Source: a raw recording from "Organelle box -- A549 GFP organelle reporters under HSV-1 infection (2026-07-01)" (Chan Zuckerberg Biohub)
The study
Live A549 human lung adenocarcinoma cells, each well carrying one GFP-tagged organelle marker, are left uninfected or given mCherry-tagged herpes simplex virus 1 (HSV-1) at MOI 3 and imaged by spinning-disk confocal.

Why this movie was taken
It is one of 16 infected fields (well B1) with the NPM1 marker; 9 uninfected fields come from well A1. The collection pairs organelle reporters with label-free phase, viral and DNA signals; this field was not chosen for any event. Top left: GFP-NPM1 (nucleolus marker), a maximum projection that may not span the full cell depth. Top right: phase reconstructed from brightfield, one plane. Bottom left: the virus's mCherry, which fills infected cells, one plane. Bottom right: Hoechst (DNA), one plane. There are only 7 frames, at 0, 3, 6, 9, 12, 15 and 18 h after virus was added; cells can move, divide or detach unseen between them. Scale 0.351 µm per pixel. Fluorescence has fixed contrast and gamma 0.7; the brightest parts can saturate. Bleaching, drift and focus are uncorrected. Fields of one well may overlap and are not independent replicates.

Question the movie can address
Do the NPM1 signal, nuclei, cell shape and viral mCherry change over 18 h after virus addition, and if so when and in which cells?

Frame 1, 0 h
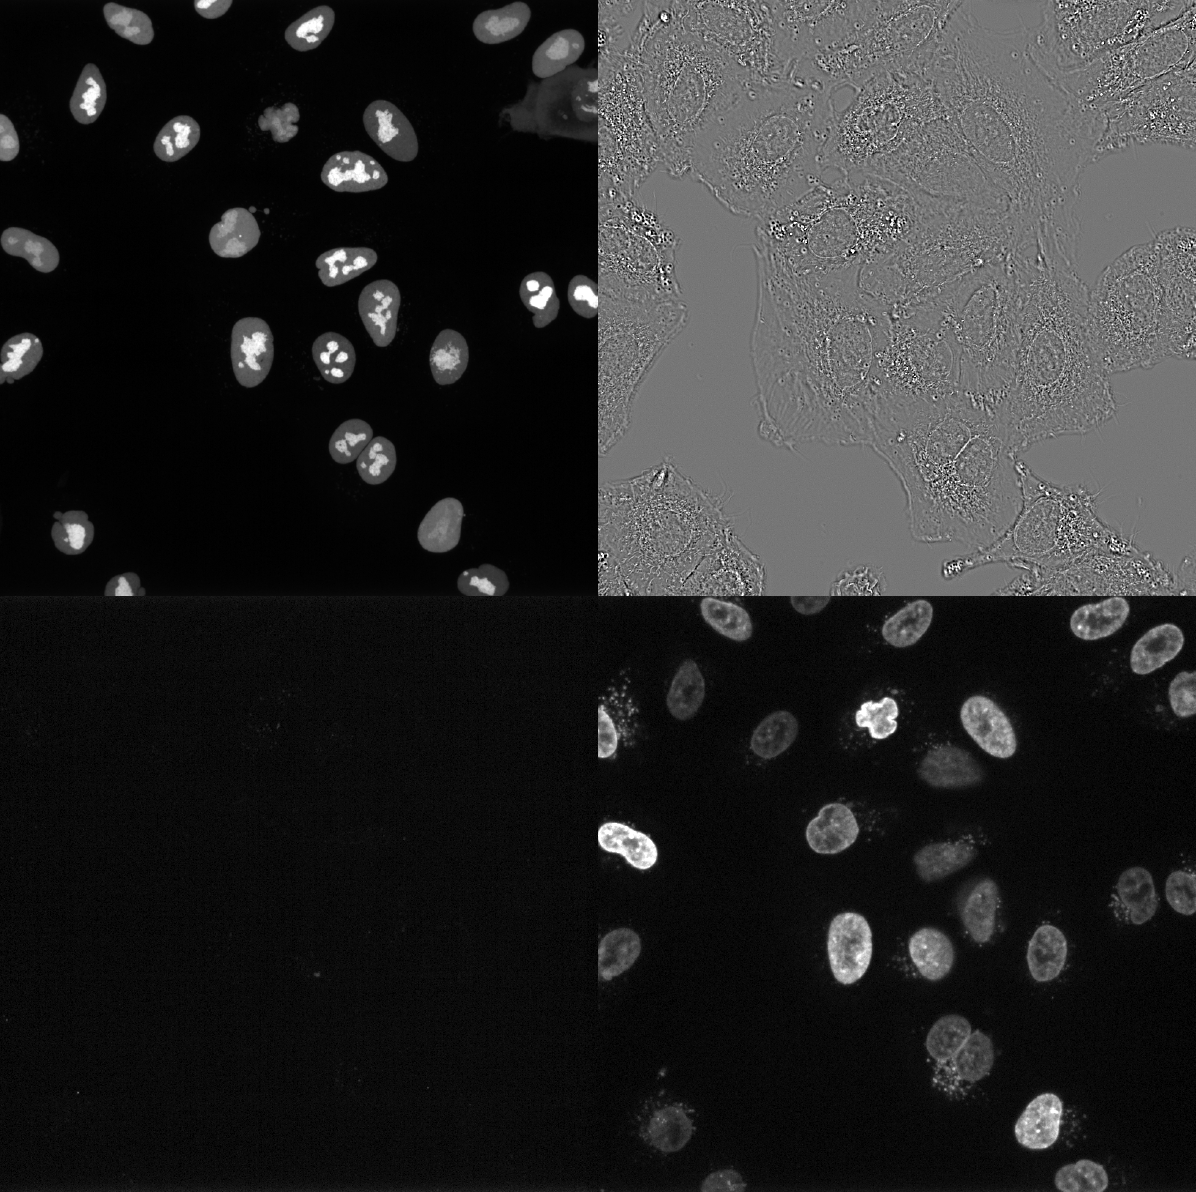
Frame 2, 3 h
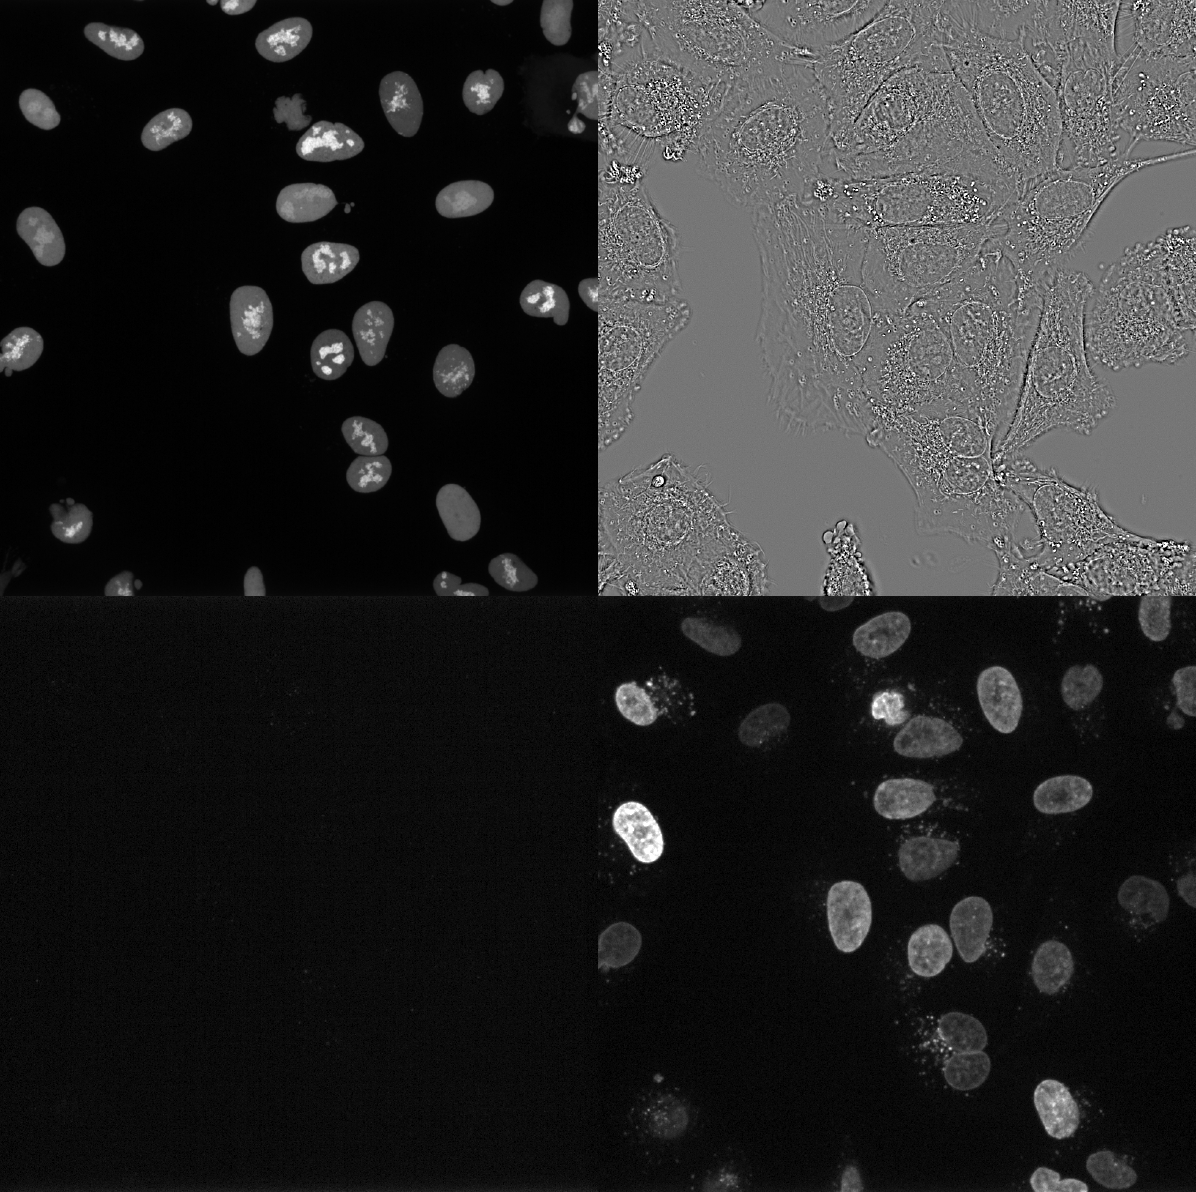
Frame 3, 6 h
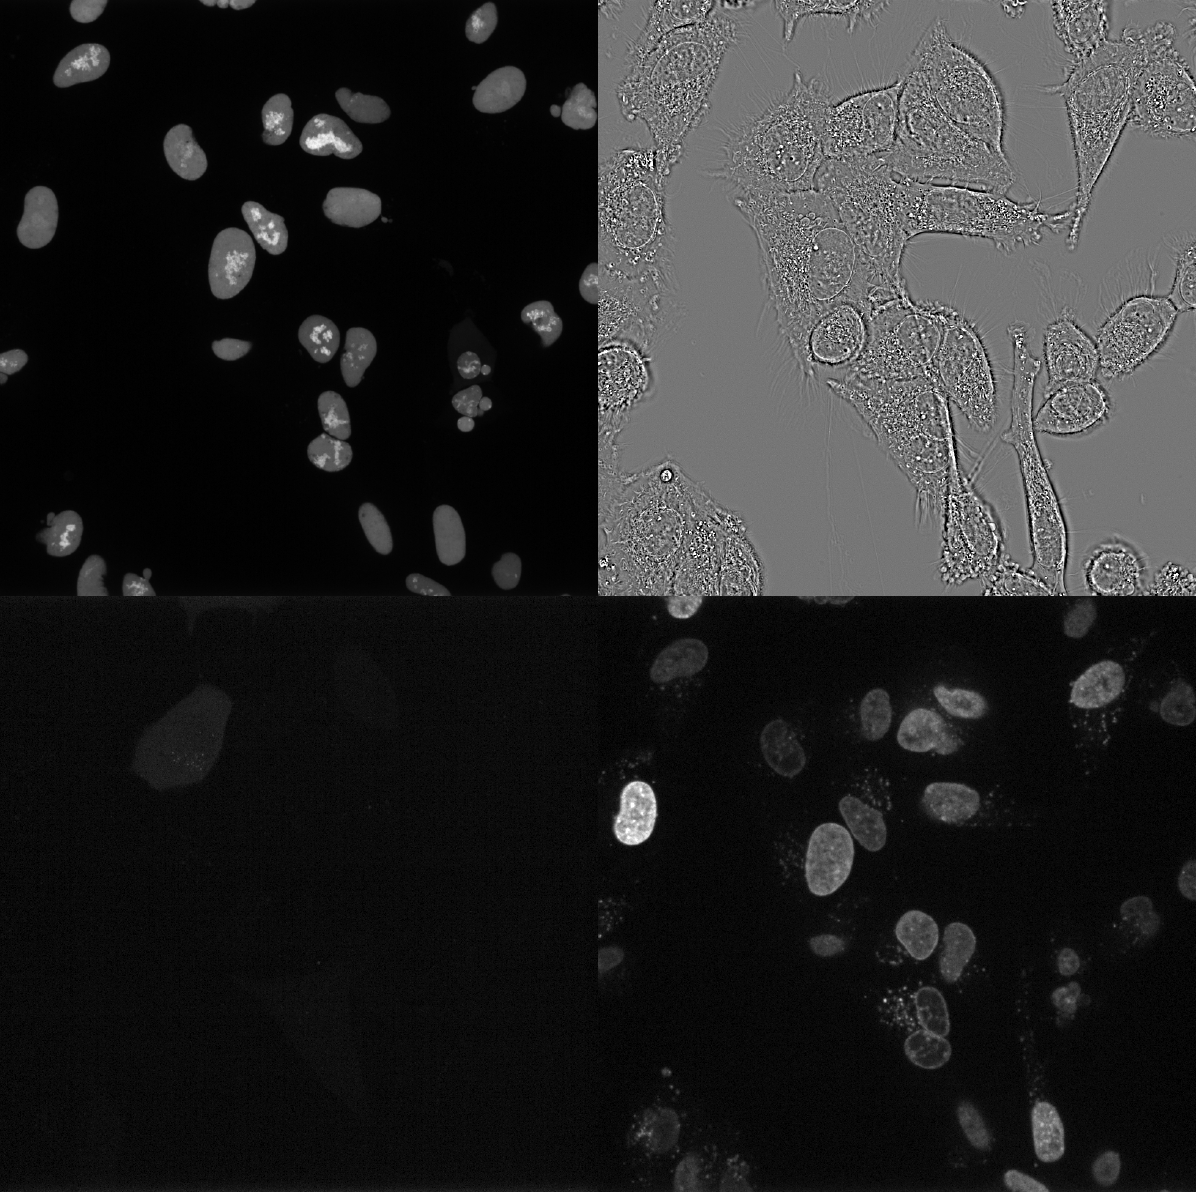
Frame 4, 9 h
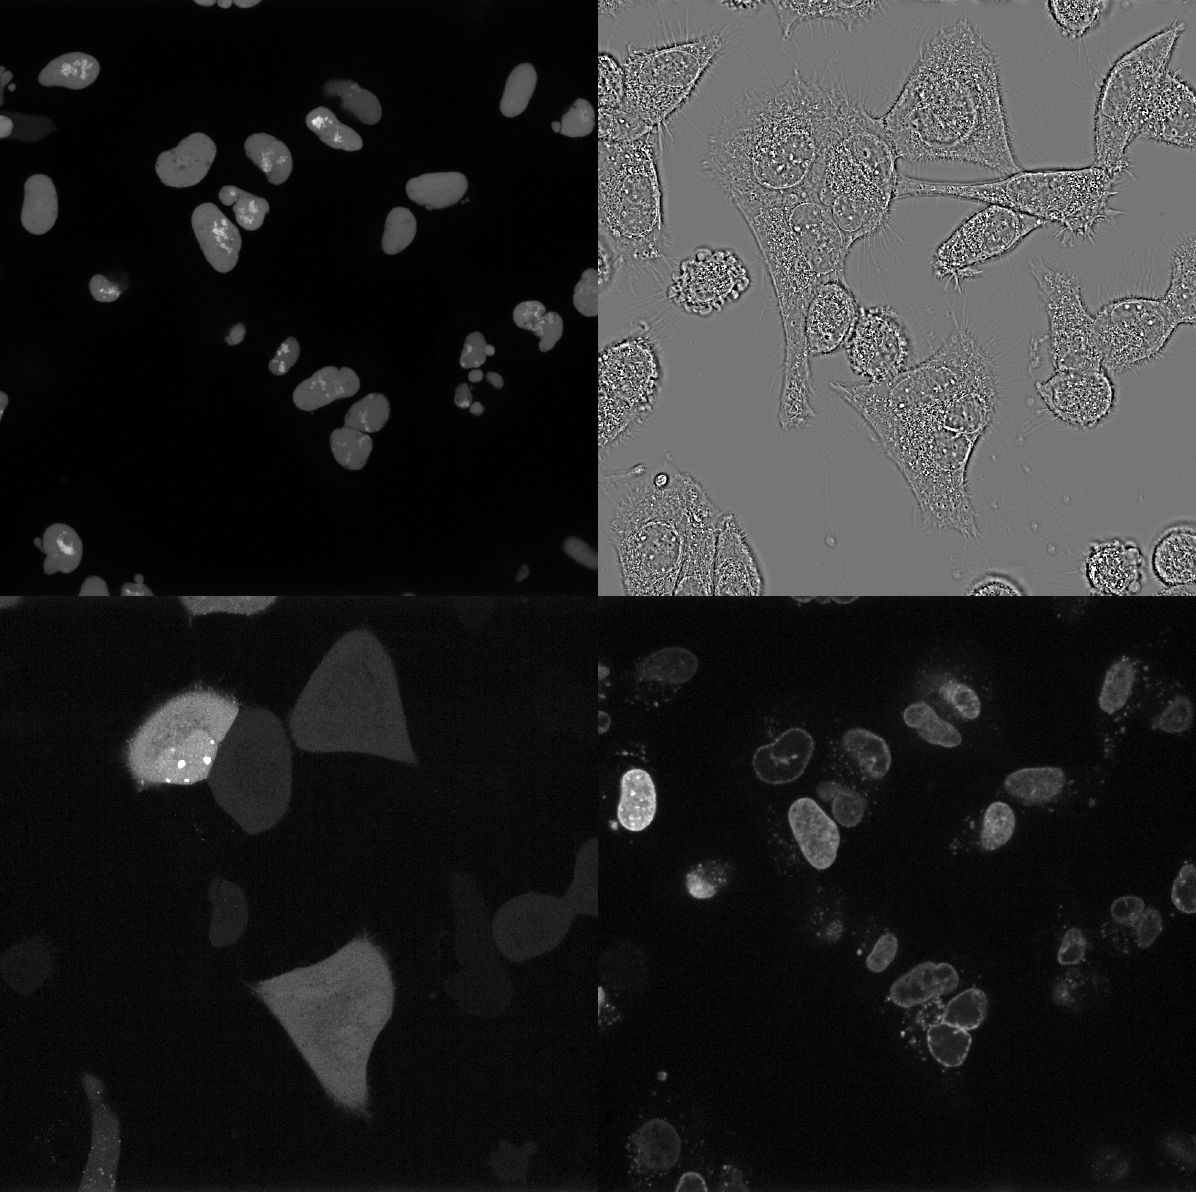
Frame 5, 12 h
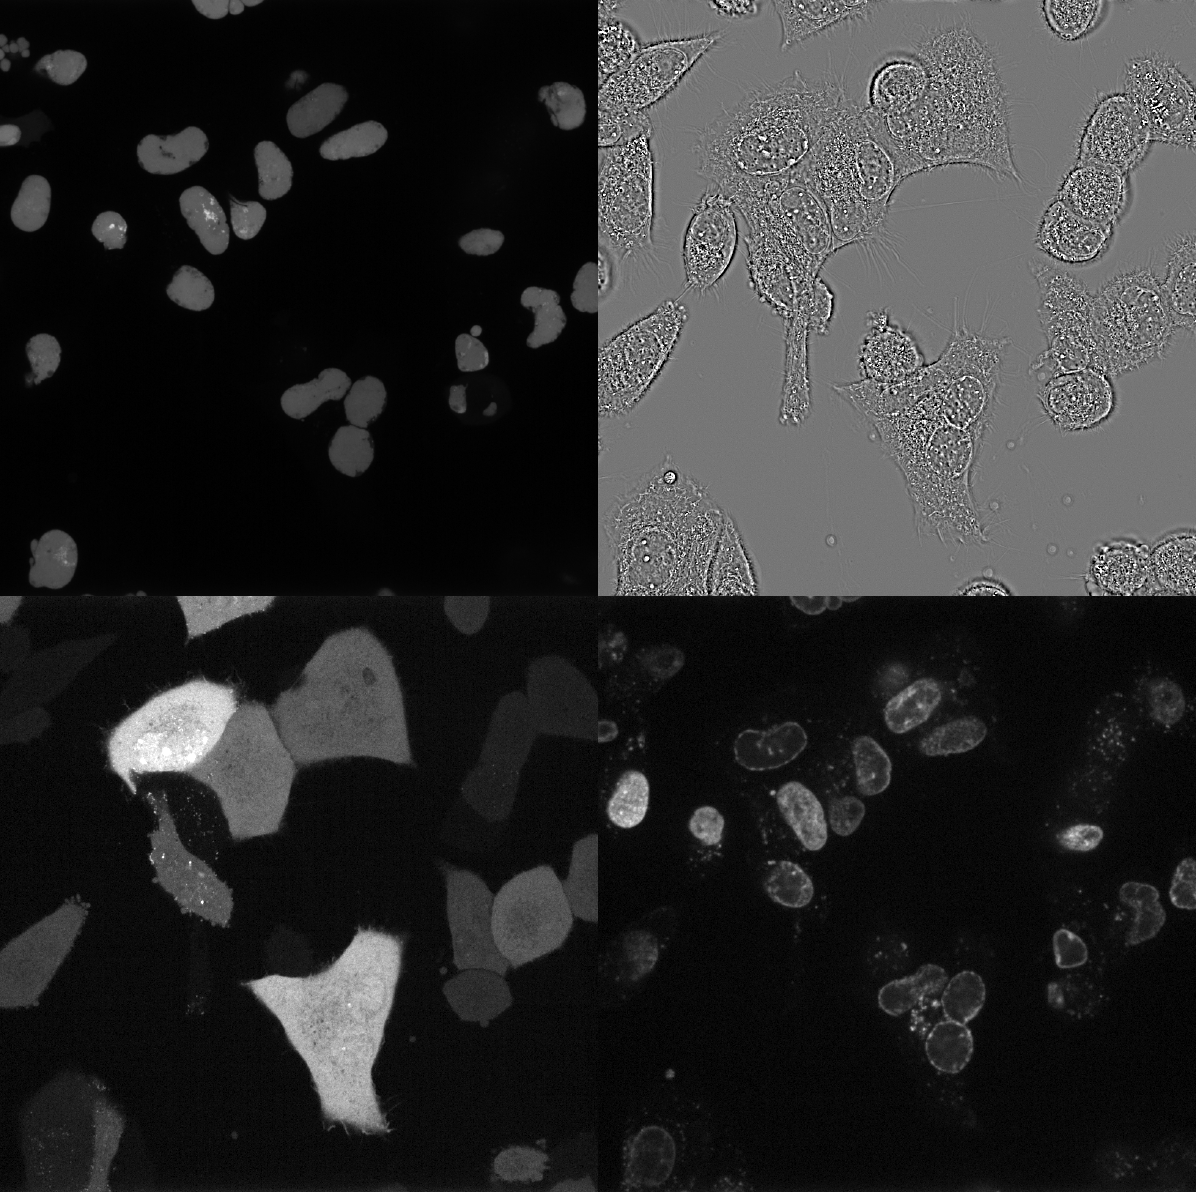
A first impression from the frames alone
Nucleoli loosen hours before the viral reporter is detectable, and in some cells that never become strongly positive. Seen: compact GFP-NPM1 bodies become thin, granular clusters by 3 h, when no cell has detectable mCherry. By 6-9 h several nuclei are nearly uniform without clear reporter. Earlier notes record that three uninfected fields kept compact nucleoli. Known: HSV-1 redistributes nucleolar proteins during infection. Inference: 3 h is early for an effect usually linked to expressed viral proteins, so candidates are incoming virion or tegument proteins, immediate-early gene expression below reporter detection, abortive infection, or a bystander or inoculum stress response. NPM1 change may report exposure earlier than the reporter does.

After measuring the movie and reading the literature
Nucleoli loosen before the herpes reporter lights up
In 44 of 56 tracked nuclei given herpes simplex virus, the nucleolus had begun to loosen three hours later, before any red viral reporter could be measured, and 24 of the 26 that could be followed later turned red.

What cannot be tested here comes first. There is one infected and one control well, no recorded mock inoculum and no viral mutant or inactivated virus, so the cause of the change is inferred.

What is seen is clear. NPM1 normally fills compact nucleoli, the cell's ribosome factories. Between 0 and 3 h the contrast between nucleoli and nucleoplasm fell by more than a fifth in 44 of 56 tracked infected nuclei, in all three infected fields measured, and in 2 of 64 control nuclei. Nucleoli became ragged and granular. In the main field contrast continued down from 4.0 at 0 h to 1.2 by 12 h. At 3 h, 0 of 64 infected nuclei had measurable mCherry. The reader's own examples vary: the pear-shaped and large left nuclei fell strongly, but the round nucleus and the pair fell only 12-17% by 3 h.

Imaging is an unlikely cause. Nucleoplasmic GFP hardly changed, unsaturated nuclei behave the same, and blur would smooth outlines. The maximum projection could hide or exaggerate the amount of NPM1 moved, so no absolute loss is claimed. The separate DNA plane agrees: DNA and NPM1 exclude each other less by 3 h in infected fields, while controls show no such trend. Skipping the tracking, or using stricter links, gives the same result.

The claim about cells that never become strongly positive is mostly wrong. Of 26 loosened nuclei followed to 12 h or later, 24 turned positive; 18 others were lost from view. Loosening is not a per-cell forecast either: 7 of 9 followed nuclei below the cut also turned positive, and the early drop did not correlate with later mCherry. One nucleus that stayed negative kept compact nucleoli among infected neighbours, which is weak evidence against a dish-wide effect.

Viral proteins can be present by then, since another reporter virus shows ICP0 at 2-3 h. I infer that early viral expression begins the loosening while mCherry is too dim, but incoming virion proteins remain possible.

HSV-1 dispersal of NPM1 is known, with UL24 implicated. The nearest opened paper, in fixed HeLa cells, found little effect on B23 until after 8-14 h. The 3 h onset in live A549 cells is what is left as new, and the GFP tag, cell type or a finer score could explain the difference. Key primary papers could not be opened. Inactivated virus, a synthesis block, UL24-null virus and a mock inoculum, imaged often over 0-6 h, would decide.

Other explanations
1. Incoming virion or tegument protein, before new expression: not excluded, not testable here. About 14%.

2. Inoculum, medium or well handling: against it, change deepens to 18 h, 97% of nuclei become positive, and one negative nucleus stays compact (n=1). For it, wells differ and no mock inoculum is recorded. About 8%.

3. Bystander or abortive infection as the main cause: against it, 24 of 26 followed nuclei turned positive. For it, 2 of 26 did not: B_1_11 id 1 (2.06 to 1.16) and id 6 (4.22, 2.54, 2.24, 2.49, 3.39), and 18 of 44 were not followed. About 2% as the general cause.

4. Focus, bleaching, saturation, projection or linking artefact: tests in checks go against it. About 1%.

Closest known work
NEAREST: PMC2885023 (opened). HeLa, MOI 5, fixed, endogenous B23 (NPM1). B23 still marks nucleoli at 7 h and is said not to be markedly affected until after 8-14 h, in line with Calle 2008 as cited there. Same: B23 is eventually dispersed. Differs: here GFP-NPM1 contrast is about 30% lower and granular by 3 h, live, in A549. Partial loosening may not have been scored there.

PMC3019417 (opened; abstract-length): HSV-1 disperses B23; UL24 is involved and sufficient alone. No early live time course.

PMC10535440 (opened passages): UL24 disperses nucleolin and B23; cells fixed at 9 and 18 h.

PMC7948757 (opened passages): ICP0 reporter seen at 2-3 h; no NPM1 data in the passages returned.

PMC9412354 (opened passages): KSHV reactivation disrupts nucleoli; calls HSV-1 UL24 a late protein.

PMC12548426 (opened passages): Oropouche virus redistributes NPM1; a different virus.

PMC5722503 (opened passages): polymerase I inhibition lowers HSV-1 ICP0 transcripts; no NPM1 time course in the passages returned.

LEFT AS NEW: only the 3 h onset followed live, nucleus by nucleus, ahead of a reporter. Calle 2008 and Lymberopoulos 2007, 2010 and 2011 did not appear in the searches and were not opened, so priority is uncertain.

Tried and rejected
Edge sharpness as a focus test: returned NaN, dropped. Early drop against later mCherry: no correlation. Early loosening as a predictor of turning positive: 24/26 against 7/9, no useful separation. Hoechst variation alone: no consistent change. Low contrast by itself as an infection sign: rejected, seen in controls. A 10% cut instead of 20%: 54 of 56 infected but also 11 of 64 control nuclei, so 20% was kept. Field overlap: peak image correlation 0.11-0.18 at 0 h, no sign of shared area. Link errors occur, for example B_1_11 id 4 at 6 h. Not run, because the dataset cannot: mock, UV-inactivated virus, synthesis block, UL24-null virus, z-stacks.

